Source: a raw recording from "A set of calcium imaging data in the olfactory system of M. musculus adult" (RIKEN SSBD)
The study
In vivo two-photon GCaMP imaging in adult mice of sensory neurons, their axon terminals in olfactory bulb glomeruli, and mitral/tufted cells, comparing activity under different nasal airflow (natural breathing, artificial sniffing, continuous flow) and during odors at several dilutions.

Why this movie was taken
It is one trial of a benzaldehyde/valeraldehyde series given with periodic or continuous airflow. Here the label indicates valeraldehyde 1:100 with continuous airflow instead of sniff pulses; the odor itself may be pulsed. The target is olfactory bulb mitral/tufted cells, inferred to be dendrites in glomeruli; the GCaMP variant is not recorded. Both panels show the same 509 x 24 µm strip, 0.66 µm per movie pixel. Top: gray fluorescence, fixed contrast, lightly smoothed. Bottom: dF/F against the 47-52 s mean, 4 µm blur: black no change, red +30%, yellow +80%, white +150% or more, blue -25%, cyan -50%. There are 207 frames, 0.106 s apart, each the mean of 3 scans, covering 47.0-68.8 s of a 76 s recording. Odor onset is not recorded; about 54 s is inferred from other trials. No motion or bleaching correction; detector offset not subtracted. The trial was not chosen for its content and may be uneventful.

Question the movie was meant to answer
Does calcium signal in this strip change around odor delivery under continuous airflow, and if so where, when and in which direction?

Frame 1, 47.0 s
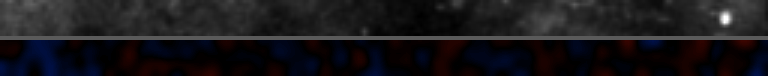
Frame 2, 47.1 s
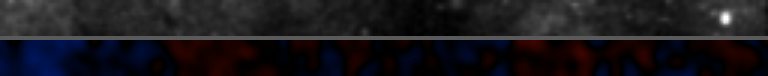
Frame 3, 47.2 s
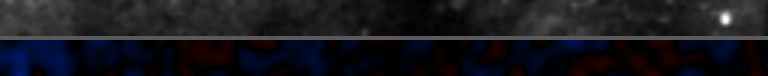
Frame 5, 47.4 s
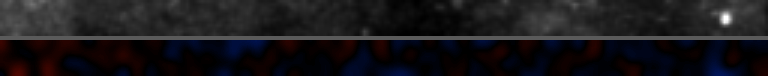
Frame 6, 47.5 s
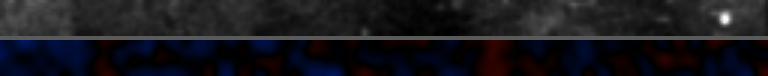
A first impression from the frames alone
One glomerulus has its own slow rhythm, joins the odor cycle in a late phase, then returns to the slow rhythm. Frames and notes: before odor this domain alone swings by about ±10% at roughly 0.9 per second, with a sharp border. During odor it locks to the 0.6 s cycle, lowest as its neighbor rises and highest about 0.2 s after the neighbor's peak. Afterwards slower swings resume, reaching about 21% at 66.2 s. Known: many olfactory sensory neurons respond to airflow pressure. Inference: this may be a breathing- or airflow-driven or spontaneously oscillating glomerulus entrained by odor-driven neighbors. A steady focal-motion rhythm would not readily change its period only during odor.

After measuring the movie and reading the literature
A restless glomerulus answers odor pulses late
Under steady airflow, one patch of a living mouse's olfactory bulb flickered irregularly while the rest of the strip stayed quieter, and it brightened late in each odor pulse; whether the odor took over that flicker or merely overlapped with it cannot be told from these recordings.

The question is whether one glomerulus at the left end of the strip has its own slow rhythm, which odor captures and then releases.

First, what failed. The rhythm does not come back after odor: amplitude near 0.93 Hz is 3.0% against 6.9% before, and the spectrum is broad. Before odor, eight peaks are spaced about 1.0 s apart, but against a null from the same domain's other odor-free periods p is 0.07, and neither sister trial with continuous flow shows the peak. Capture by the odor cannot be judged. Slow power under the odor cycle (360) matches that before (343-394) and exceeds a simulated quiet domain with variable odor responses (26-286). Yet in the other valeraldehyde trial slow power rises from about 40 to 279 during odor, so odor responses can make such power themselves. I therefore withdraw the earlier claim that the two signals simply add.

What stands is narrower. In 6 of 6 odor-free windows from 3 of 3 continuous-flow trials, this domain had the largest shared fluctuation of 13 tiles along the strip (7.7-9.2%; others at most 5.5%). Before odor in this trial it barely correlated with in-plane motion (0.04, 0.08), in a test that recovers injected motion. Some measures go the other way: r is 0.21 with lateral motion after odor, and -0.32 with the bright spot's brightness before odor in trial 88. Axial motion has no test here. A heartbeat seen through three-scan averaging is unlikely, because such a signal would pass at only about 0.12 of its size.

During odor the domain gains a 13% component at 1.66 Hz, where odor-free windows give at most 2.8%. It lags its neighbour by 0.24 s and changes abruptly at the border, unlike spilled light. In 7 of 10 cycles it peaked two frames after the neighbour. In the other valeraldehyde trial, under periodic flow, it is later still, 3-4 frames in 8 of 10 cycles. Its average low point sits at baseline, so inhibition is not shown.

The cause is untested. A plausible reading is a glomerulus with ongoing output and a late, weak response to valeraldehyde; benzaldehyde drives it strongly in 3 of 3 trials, and periodic flow alone paces it in 2 of 2 pre-odor windows. Varied latencies and fluctuating baselines are known for mitral and tufted cells (PMC6597857), as are flow-locked phases without odor (PMC7378796). The probable source paper could not be read. What is left as new is one restless domain in one field. A breathing trace, flow switched off, a structural channel and repeats would settle it.

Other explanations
1. An autonomous slow oscillator captured by odor and released (first reader). For: 8 fairly even peaks; a clear 0.6 s component. Against: the rhythm does not return, and 0 of 2 sister trials show it. Capture itself untestable here. About 10%.
2. Breathing, heartbeat or axial motion local to L. For: about 1 Hz is near anesthetized breathing (0.79 Hz, PMC3610170); the adverse motion values listed above. Against: motion peaks at 1.2 and 3.8 Hz while L's peak is 0.48-1.67 Hz across continuous windows. Not excluded: there is no structural channel or breathing trace. About 15%.
3. Scattered light or detector sag. Against: lag, sharp step, flat profile inside L; it cannot act before odor. About 2% for the odor part.
4. Lateral inhibition with rebound and no odor input of L's own. For: C1 and C2 oscillate out of phase with the neighbour (9 and 14%). Against: the different timing of C2 and L, and single-cycle rises of about 50%. No blocker or input recording. About 3% as the sole cause; a contribution is possible.

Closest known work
NEAREST, PMC6597857 (opened): two-photon imaging of mitral and tufted cells with artificial inhalation. Same: varied excitation latencies, and baseline activity that fluctuates over a trial. Differs: single cells and discrete inhalations. Left as new: one whole glomerular domain fluctuating more than the rest of a strip under steady flow, in 3 of 3 trials of one field.
PMC7378796 (opened): baseline sniff-locking with cell-type phases. Same: flow-locked phase without odor. Differs: natural breathing.
PMC3610170 (opened): respiration-linked mitral/tufted signals in clean air, anesthetized breathing 0.79 Hz. Differs: flow and breathing not separated.
PMC5179112 (opened): stimulated glomeruli reduce ongoing mitral/tufted activity; relevant to rival 4. Differs: unit recordings, optical stimulation.
PMC3027679 (opened): nasal airflow itself imposes rhythm on the bulb in double-tracheotomy rats. Differs: rat electrophysiology.
PMC3432043 (opened): respiration-related slow oscillations in freely breathing rats. Differs: no steady-flow condition in the passages read.
PMC6367436 (abstract only): lateral inhibition is sparse and depends on cell type.
PMC2227320: not in the open collection.

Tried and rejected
Addition instead of capture: claimed in the first version, withdrawn after the sister valeraldehyde trial showed slow power rising with odor. Inhibition of L: withdrawn, its average low point is at baseline. 'Opposite phase': corrected to about 0.4 cycle. 'About 0.2 s' as a general lag: it holds in this trial, not in trial 94. A simple noise null gave p 0.042 for the 0.9 Hz peak, a null from the same domain gave 0.07; rhythmicity not accepted. Repeated frames: none; saturation 0.03-0.07%. First motion script stopped on an argument error, corrected. The spot is unreliable during odor because its surround responds; there r with spot y is 0.51 and with brightness -0.53.
Could averaging, excerpting or projection make it? Averaging three scans passes a true 8.5 or 10.4 Hz signal as 0.93 Hz at gain 0.11-0.13, so a heartbeat alias would need a very large raw change confined to L: unlikely, not excluded. The excerpt gives only about 7 slow cycles before odor, which limits every rhythm test. A single optical plane cannot separate axial motion. Percentages come from 8-bit display values with gamma 0.8 and offset not subtracted, so they are approximate.

